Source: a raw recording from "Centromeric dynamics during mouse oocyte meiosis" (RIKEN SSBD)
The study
A collection of confocal time-lapses of mouse oocytes in meiosis, made to study SUMO, PIAS ligases, Sgo2 and PP2A at centromeres, and centromeric cohesion.

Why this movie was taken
It is one of several recordings of oocytes expressing mNeonGreen-PIAS(dn)-Rec8f(nc)-CENP-C, a dominant-negative PIAS tethered to kinetochores through what is, by its name, a non-cleavable Rec8 fragment. A companion set uses the cleavable fragment. Left panel: fluorescence, a maximum projection of 10 planes 2.6 µm apart; green is mNeonGreen on the fusion, magenta is H2B-mCherry (chromosomes). Right panel: transmitted light, middle plane only. The field is 30 µm, 0.119 µm per pixel. There are 161 frames about 5.86 min apart, from 0 to 937.1 min; the meiotic stage at time 0 is not recorded. Four frames are missing and black. Jumps of the whole field are probably the microscope re-centring. Images are smoothed, gamma 0.8, with fixed contrast per channel and uncorrected bleaching; a weak channel may show mostly background. Depth is lost in the projection, and chromosomes can leave the small field.

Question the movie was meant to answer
In an oocyte expressing the non-cleavable tethered fusion, where and when is the green signal seen, and how do the chromosomes behave over the recording?

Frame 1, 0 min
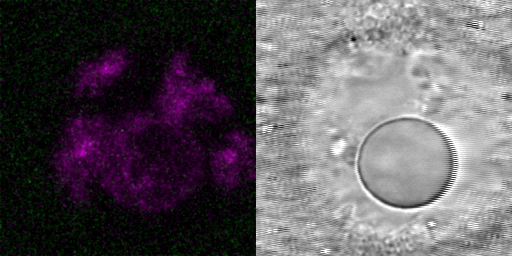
This mouse oocyte is still in prophase I, with an intact germinal vesicle. Transmitted light shows smooth nucleoplasm bordered by granular cytoplasm and holding one large spherical nucleolus, about 12 µm across, which normally disperses around nuclear envelope breakdown. H2B-mCherry marks decondensed chromatin, partly wrapped around the nucleolus and partly in separate patches. Their brighter spots are probably clustered pericentromeric heterochromatin. No individual bivalents are resolved.

From other work, when meiosis resumes, chromatin condenses into 20 bivalents whose homologues are held together by chiasmata and Rec8 cohesin along the arms. A spindle captures the kinetochores, and at anaphase I separase cleaves arm Rec8, while Sgo2-PP2A keeps centromeric Rec8 dephosphorylated and protected, so sister chromatids stay paired until meiosis II.

The experiment probes local SUMO signalling in this system. CENP-C should deliver dominant-negative PIAS, a SUMO ligase, to kinetochores. The non-cleavable Rec8 linker should keep it there even when separase is active, whereas the cleavable version could release it; endogenous Rec8 presumably remains cleavable in both.

No centromeric mNeonGreen foci are present. The faint mNeonGreen signal is two to three times higher in the cytoplasm than in the nucleoplasm, so the fusion is probably already made but kept out of the nucleus, away from the centromeres. Some of that cytoplasmic signal could be autofluorescence.

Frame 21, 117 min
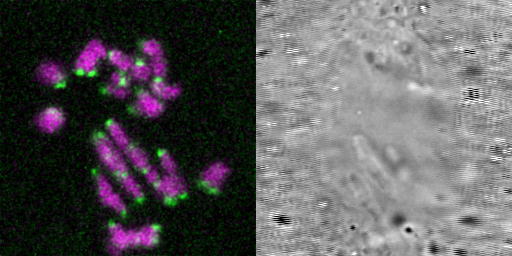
The oocyte has resumed meiosis and entered prometaphase I. The nucleolus shrinks by 41 min and is gone by 47 min, along with the clear nuclear outline, so the germinal vesicle breaks down in about that window.

Chromatin that had wrapped the nucleolus condenses into a cluster by 59 min, then resolves into separate bivalents by 100 min, presumably through Cdk1-driven condensation.

The fusion was largely excluded from the nucleus until 35 min. Its nucleoplasmic signal rises at 41 min and nearly matches the cytoplasm at 47 min, when the first mNeonGreen foci appear; these brighten until 70-100 min. Loss of the nuclear barrier therefore probably gives a pre-existing cytoplasmic pool access to centromeres, although continued translation could also contribute. The foci sit at chromosome tips, as expected for CENP-C targeting on telocentric mouse chromosomes.

By 117 min several bivalents, each about 6 µm long, lie roughly parallel with foci at opposite ends, suggesting that an unlabelled spindle is pulling homologous kinetochores apart against arm cohesion. The longest rods, 9-12 µm, have extra foci partway along and are probably two bivalents lying end to end. Other bivalents remain scattered, so congression is incomplete.

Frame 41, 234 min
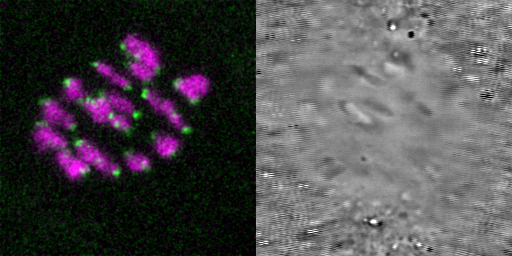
The oocyte is still in prometaphase I, slowly turning a scattered set of bivalents into a rough plate. Bivalents keep changing neighbours and orientation, and some still lie well away from the group at 176-217 min. By 234 min most have gathered into a broad band, many lying roughly parallel and across it with mNeonGreen foci at opposite ends. This suggests that more homologous kinetochore pairs are now pulled toward opposite poles. In other mouse oocytes, congression takes about four hours in meiosis I (PMC6680117), with kinetochore-microtubule attachments repeatedly corrected; the reshuffling here fits that.

No homologues separate, so arm cohesion is probably intact and separase still restrained. The fusion stays at chromosome ends and has not visibly prevented tension or alignment. Its foci fade slowly and steadily, by about a quarter from 117 to 234 min, as bleaching would produce, although turnover at kinetochores is not excluded.

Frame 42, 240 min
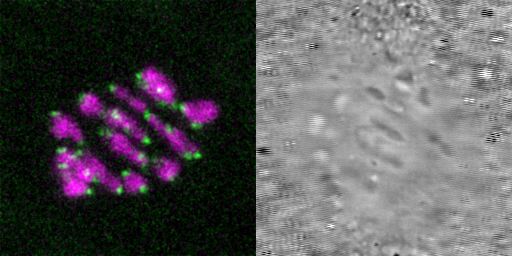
The oocyte stays in prometaphase I, and within this one interval its bivalents become slightly better aligned. Most of the displacement is shared by the whole group, so it reflects the spindle or field moving; relative to their neighbours, most bivalents shift only about a micrometre. The crowded centre now reads as two separate, nearly parallel bivalents with mNeonGreen foci toward opposite ends, and the bivalent at the group's edge sits a little closer to the band. This fits homologous kinetochores being pulled toward opposite poles, with small adjustments still being made, although projection could have hidden the central pair before.

One long rod now has foci partway along it and two at one end. Overlapping bivalents are the likeliest explanation; separated sister kinetochores would look similar, so this is no evidence of lost centromeric cohesion.

The homologues remain joined, and the foci are no weaker than at 234 min, so no further loss of the fusion from kinetochores is evident.

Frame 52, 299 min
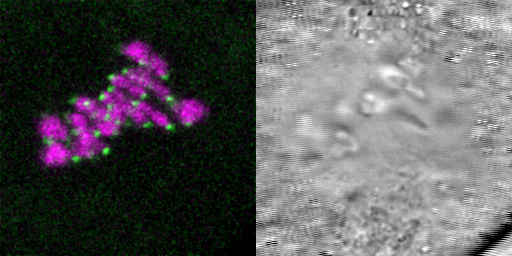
The oocyte is finishing most of its congression and approaching metaphase I, but it has not settled there. Bivalents are still loosely spaced and swap neighbours at 252-258 min, so the better alignment I noted at 240 min was part of continuing reshuffling. Between 269 and 287 min they close up into a plate roughly 6-7 µm thick that remains compact, though bent, at 299 min. Many mNeonGreen foci now line its two faces, as expected if most homologous kinetochores are pulled toward opposite poles. The probable spindle axis, read from the elongated bivalents, has barely turned.

One rounded chromatin mass, probably a bivalent seen partly end-on, comes close to the plate at 281 min but lies several micrometres toward one pole side at 287-299 min. Its attachment may still be unbalanced.

No homologues separate, so arm cohesion probably holds. Foci persist at chromosome ends, and the tethered fusion has not prevented plate formation.

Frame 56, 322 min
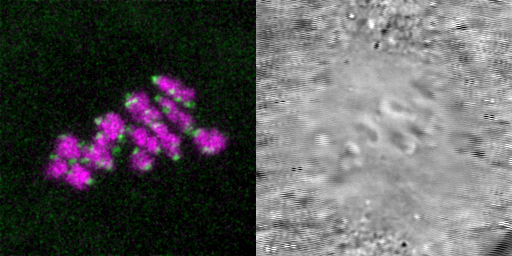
The oocyte holds the metaphase I-like plate it has just built, rather than dismantling it. The bivalents stay tightly packed through 305 min. From 310 min small gaps open between them, but the band is no thicker than at 299 min, and is in fact thinnest at 310-316 min. By 322 min several parallel bivalents stand apart on one side while the other side holds rounded masses. Most bivalents keep the same neighbours throughout, as expected once kinetochore-microtubule attachments have stabilised. The small changes probably reflect a bending or slightly tilting plate, with some bivalents turning toward an end-on view.

This is not anaphase: the gaps lie mainly between whole bivalents, and no two chromosome sets move apart toward opposite poles. Arm cohesion probably still holds. The rounded outlier approaches its neighbours at 310 min but remains on the same pole side at 322 min. It may be poorly attached, or may lie on a part of the plate that projects to one side.

The tethered fusion persists as mNeonGreen foci at chromosome ends. Its brightness varies between frames without clear loss over this interval.

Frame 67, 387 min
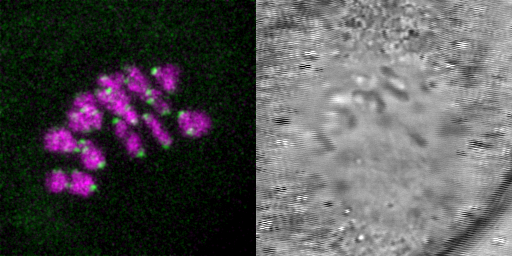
The oocyte remains in a metaphase I-like state, more than five hours after germinal vesicle breakdown, while its plate bends and appears to tilt. The bivalents lie in loose rows at 346-351 min, then form an arc by 375 min that persists, more open, at 387 min. Most keep their neighbours through these changes, so the group is deforming as a unit rather than repeatedly dispersing, although local adjustments continue. Bivalent axes change direction along the arc and roughly converge on its concave side. They may be following microtubules that fan toward a pole there, but the spindle is unlabelled and projection could exaggerate the curvature.

Homologues appear to remain joined: several elongated bivalents carry mNeonGreen foci at opposite ends, and no two chromosome sets segregate. Arm cohesion and separase restraint therefore probably persist. The rounded outlier stays near one end of the group.

The cell edge lies about 1 µm nearer the chromosomes than at 322 min, perhaps early spindle migration, although drift in focal plane could mimic this. The fusion remains at chromosome ends, its foci fading slowly.

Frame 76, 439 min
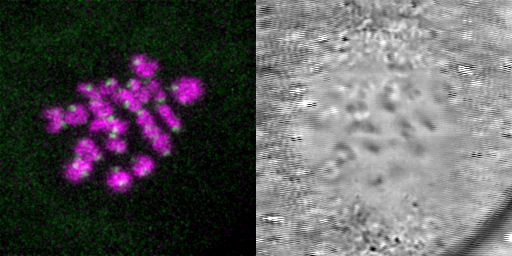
The oocyte still holds its bivalents in a metaphase I-like arrangement, and the plate probably turns toward the viewer. The arc packs more tightly at 404-410 min, then opens from 422 min; by 433-439 min bivalents occupy the formerly empty concave side, and the group spans about 19 by 16 µm. This looks like scatter, but neighbours are largely kept from one frame to the next, the outline rounds up gradually rather than breaking, and more bivalents look round, as if seen end-on. More of them also come into focus together in the single transmitted-light plane, as expected when a plate tilts toward face-on. Some bivalents sliding along microtubules could add to the widening.

Near the rounded outlier, elongated bivalents stay roughly parallel, so bipolar tension probably persists and the spindle axis is still oblique. No two sets separate, so this is not anaphase.

The fusion remains at kinetochores; its foci fade slowly, with no abrupt dimming. The cell edge stays about 17-18 µm away, so the spindle shows no net approach to the cortex in this interval.

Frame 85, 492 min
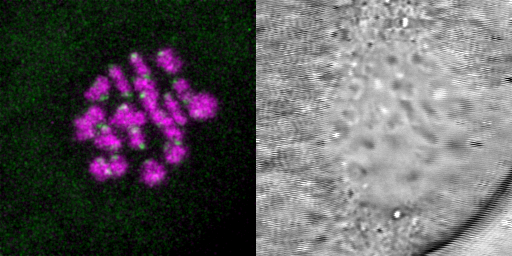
The oocyte is probably in metaphase I, about seven hours after germinal vesicle breakdown, with its plate now seen obliquely to nearly face-on. At 457-469 min many bivalents lie as parallel rods in a broad stack, with mNeonGreen foci at their ends, as expected if homologous kinetochores are pulled toward opposite poles. From 480 min the outline becomes rounder, about 17 by 16 µm at 492 min, and many bivalents appear as separate round or ring-like bodies in focus together in one transmitted-light plane. A dispersed, prometaphase-like cloud would not lie so flat. The bivalents also keep recognisable positions relative to one another.

The rods tilt together one way until 474 min, then swing back by 492 min, which suggests that the spindle itself rocks. The rounded outlier stays at the plate's edge.

No two sets separate, so arm cohesion probably holds and the metaphase wait continues. The fusion's foci are still clear but keep fading gradually, as bleaching or slow turnover would produce.

The cell edge is nearer, by about 2 µm at 474 min and more by 492 min; spindle migration is likely, but focal drift is not excluded.

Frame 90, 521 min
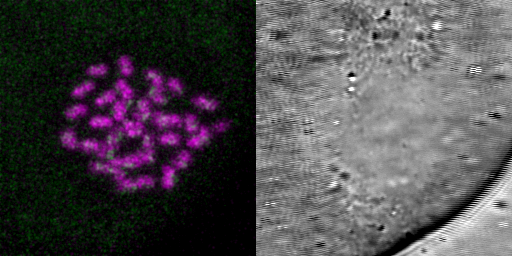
The oocyte has probably entered anaphase I: homologues come apart abruptly between 515 and 521 min, nearly eight hours after germinal vesicle breakdown. Up to 515 min thick bivalents persist in a plate seen nearly face-on, including the rounded outlier; one frame later they are replaced by roughly thirty or more smaller, thinner bodies, consistent with dyads. So sudden and general a change fits APC/C activating separase, which cleaves arm Rec8 and releases chiasmata.

Two separated sets are not resolved, but chromosomes also vanish from the middle transmitted-light plane, in which many bivalents had been in focus. The sets are therefore probably moving above and below it along a spindle tilted toward the viewer and overlapping in projection. A focus shift could contribute.

mNeonGreen remains on many dyads, often mid-body, as expected if sister arms splay from paired centromeres. The fusion therefore probably stays at kinetochores while separase is active. Its foci lose about a third of their contrast in this one interval, faster than the slow earlier fade; depth, blur or some release could each explain that.

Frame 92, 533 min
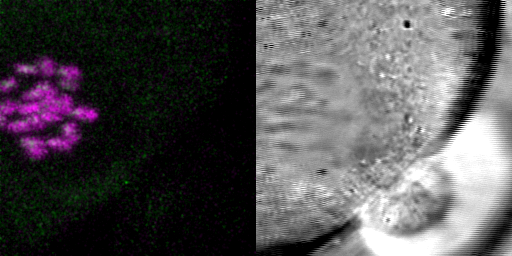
The oocyte begins to deform its cortex for the first polar body, which supports anaphase I near 521 min. The smooth cortex bulges outward in a folded protrusion about 16 µm wide at 527 min. By 533 min the section there shows a rounded body about 10 µm across against the cortex. In other mouse oocytes, loss of Cdk1 activity at anaphase drives F-actin that pushes the spindle into the cortex and makes it protrude (PMC6168559), and the same may be happening here. The rounded body contains no H2B-mCherry, so it may be a transient cortical bleb or a slice through a larger polar body; a completed polar body is not shown.

A compact group of dyads remains in the oocyte about 17 µm from the protrusion. The other set is not resolved: two faint H2B-mCherry bodies lie near the protrusion's base at 527 min and are gone by 533 min, so they may be polar-body chromosomes near the edge of the imaged depth, or laggards. A field jump crops the retained group, preventing a count.

mNeonGreen persists on several retained dyads, so the tethered fusion probably stays at kinetochores past anaphase onset.

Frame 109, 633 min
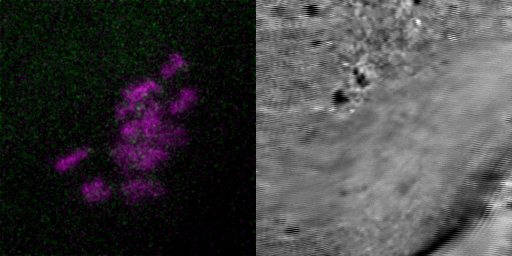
The oocyte has completed homologue segregation and is passing into meiosis II. At 551 min a second H2B-mCherry mass lies about 28 µm from the retained set, beyond the oocyte boundary. By 568 min a continuous boundary separates the two, supporting anaphase I and polar-body formation.

The retained dyads pack into a mass roughly 7 by 9 µm by 568 min and stay compact until 597 min, as in the interkinesis of other mouse oocytes, which lasts about 40 min (PMC6680117). They then spread from 609-615 min, and by 633 min separate bodies span about 17 µm. No nucleus reforms, as expected when Cdk1 activity recovers before S phase; the dispersal probably marks prometaphase II, as a new spindle captures sister kinetochores. The chromosomes lie in a granule-poor zone near the cortex, probably the spindle region.

A rod and a rounded body sit apart from the group. Each holds about 6-8% of the visible H2B-mCherry, close to the 5% expected for one of 20 dyads and well above the 2.5% for a chromatid, so they are probably uncongressed dyads.

mNeonGreen is clear on the compact set, so the fusion outlasts anaphase I, but it drops sharply between 597 and 621 min and is barely above background by 633 min. Bleaching alone is too slow for this; unpacking, greater depth, since H2B-mCherry also dims, or loss from kinetochores could contribute.

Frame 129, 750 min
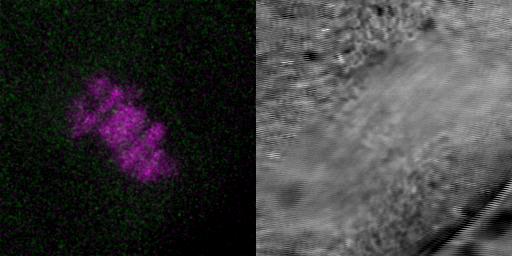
The oocyte has gathered its dyads into a probable metaphase II plate. At 650 min they still lie in separate clumps; by 674-691 min these join into a group about 12 µm across, with arms projecting from both sides. By 732 min the group narrows to a band that persists at 750 min, roughly 15 by 6-7 µm with a ragged edge. Sister kinetochores are probably becoming attached to opposite poles of the new spindle.

The plate crosses an elongated granule-poor zone running parallel to the cortex, probably the unlabelled spindle, which commonly lies this way in mouse eggs.

The isolated bodies seen at 633 min are no longer separate by 674 min, which favours uncongressed dyads, although single chromatids remain possible. No two sets move apart, so there is no sign of anaphase II; mouse eggs normally arrest here.

A few mNeonGreen flecks accompany chromosomes until 691 min, but none is convincing at 750 min. Bleaching or dilution could hide remaining fusion, so its loss is not established.

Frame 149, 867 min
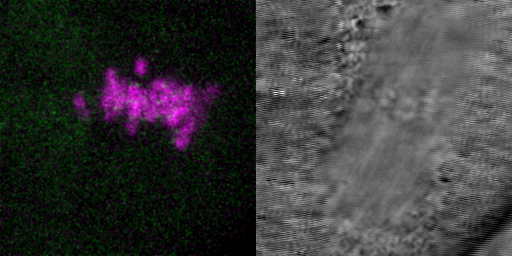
The oocyte holds a metaphase II-like plate, but some chromosomes cannot stay on it. One small body lies off the plate at 767 min, and by 808 min four do, two on each pole side and several micrometres away. Only one is clearly separate at 849 min and two at 867 min, so some probably return, although others could have left the imaged depth.

Each stray body is about 3 by 2 µm and usually holds 3-4.5% of the visible H2B-mCherry, roughly half that of the isolated dyads at 633 min. Together with the two-sided distribution, this favours single chromatids, which lack a sister to balance poleward pull. Small dyads are not excluded, because mouse chromosomes differ about threefold in size. Tethered dominant-negative PIAS might weaken centromeric cohesion or its protection, but nothing here shows that cause and a control is needed.

Most chromosomes stay together in a ragged plate, so this is not a general anaphase II. Plate and granule-poor zone turn together by roughly 35-40° while the cortex barely changes direction, suggesting that the spindle rotates.

mNeonGreen is weak until 855 min. At 861 min H2B-mCherry brightens by about a third and about a dozen mNeonGreen foci reappear on the chromosomes, so the fusion had persisted at kinetochores while depth or focus partly hid it.

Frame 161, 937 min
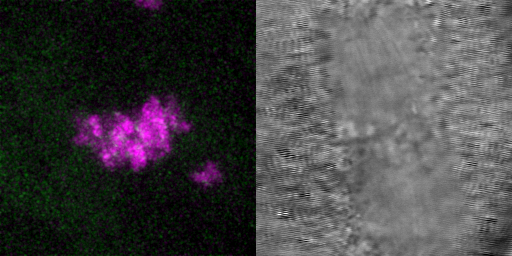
The oocyte remains in a metaphase II-like arrest almost seven hours after anaphase I, with a few chromosomes still unstable on the spindle. At 879 and 914 min the plate resolves into parallel rods lying along the spindle axis, and fine streaks in the granule-poor zone run roughly the same way, supporting a bipolar spindle. The two strays of 867-879 min touch or nearly rejoin the plate by 890-902 min. One carries a single mNeonGreen focus at its plate-facing end at 879-884 min, as expected if its kinetochore leads it back. At 914 min a rod about 3 µm long lies off the plate again, and by 937 min one body is about 15 µm from the plate's centre toward one pole and another about 10 µm away on the opposite side.

The small returning strays fit single chromatids lacking a sister to balance poleward pull. The 10 µm stray is larger, about 4 by 3 µm with about 5% of the visible H2B-mCherry, so it may be a poorly attached dyad. The far body is cut by the field edge, so its origin is uncertain.

Most chromosomes stay together, so any cohesion loss is limited and anaphase II has not begun. Roughly ten to seventeen weak mNeonGreen foci mark the chromosomes in most frames. The tethered fusion therefore still occupies kinetochores in meiosis II, far more faintly than in meiosis I.

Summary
Meiosis must release cohesion in two steps: separase first cleaves arm Rec8 to separate homologues, while Sgo2-PP2A protects centromeric Rec8 to keep sisters paired. This oocyte begins in prophase I with an intact germinal vesicle, which breaks down at about 41-47 min. Chromatin resolves into bivalents by 100 min, and the probable spindle pulls homologous centromeres toward opposite poles. Bivalents reshuffle for about four hours and form a plate at 281-299 min. The plate then persists: bivalents largely keep their neighbours, and the apparent scatter by 439-515 min is best explained by the plate bending and tilting from edge-on toward face-on. Homologues separate abruptly between 515 and 521 min, consistent with separase activation. The cortex protrudes from 527 min, and a boundary separates a second chromosome mass from the oocyte by 568 min. Without reforming a nucleus, retained dyads spread at 609-633 min and gather into a plate by 732-750 min. This plate persists to 937 min, with a few unstable chromosomes but no general anaphase II, resembling metaphase II arrest.

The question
The movie largely answers it. Before breakdown the fusion is probably cytoplasmic and shut out of the nucleus. Centromeric foci appear at 47 min, peak at 70-123 min and mark bivalent ends, where telocentric mouse centromeres lie. They fade slowly through meiosis I, remain on dyads at 521-533 min and on the compact set until 597 min, and then drop sharply. Few are seen at 633-855 min, but about a dozen weak foci return at 861-937 min, when H2B-mCherry also brightens, so the fusion persists into meiosis II. That fits a non-cleavable linker but does not prove it: foci also survive anaphase I and persist into meiosis II in two companion oocytes with the cleavable linker. Homologues separate and a metaphase II-like plate forms, so the fusion does not block meiosis I. Late strays (767-937 min) may include single chromatids, but sisters are unresolved.

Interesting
1. Small bodies leave the metaphase II plate on both sides (808 min), and some probably return. Most hold about half the H2B-mCherry of earlier isolated dyads, which favours single chromatids and partial loss of centromeric cohesion; a larger stray at 937 min may be a dyad. Strays also occur in a second non-cleavable oocyte and in one of two cleavable ones, so they cannot be assigned to the linker. Confidence is high that they are unstable, moderate that some are single chromatids. Chromosome spreads with centromere counts, compared with cleavable-linker and untethered controls, would test this.

2. Meiosis I keeps near-normal time despite the tethered fusion: about four hours from breakdown to a plate, then nearly four more to anaphase, matching about four hours each in other mouse oocytes (PMC6680117). Kinetochore attachment is therefore probably not grossly disturbed. Confidence is moderate, since tilt hides part of the plate. Three-dimensional tracking with labelled microtubules would test it.

3. The foci drop sharply as the dyads unpack (597-621 min), yet weak foci return at 861 min. Depth and unpacking probably account for part of the drop, while bleaching, turnover or partial release may add to it. Confidence is high that some fusion remains, low in the cause of the decline. Sparse imaging and anti-mNeonGreen staining of metaphase II eggs would test it.

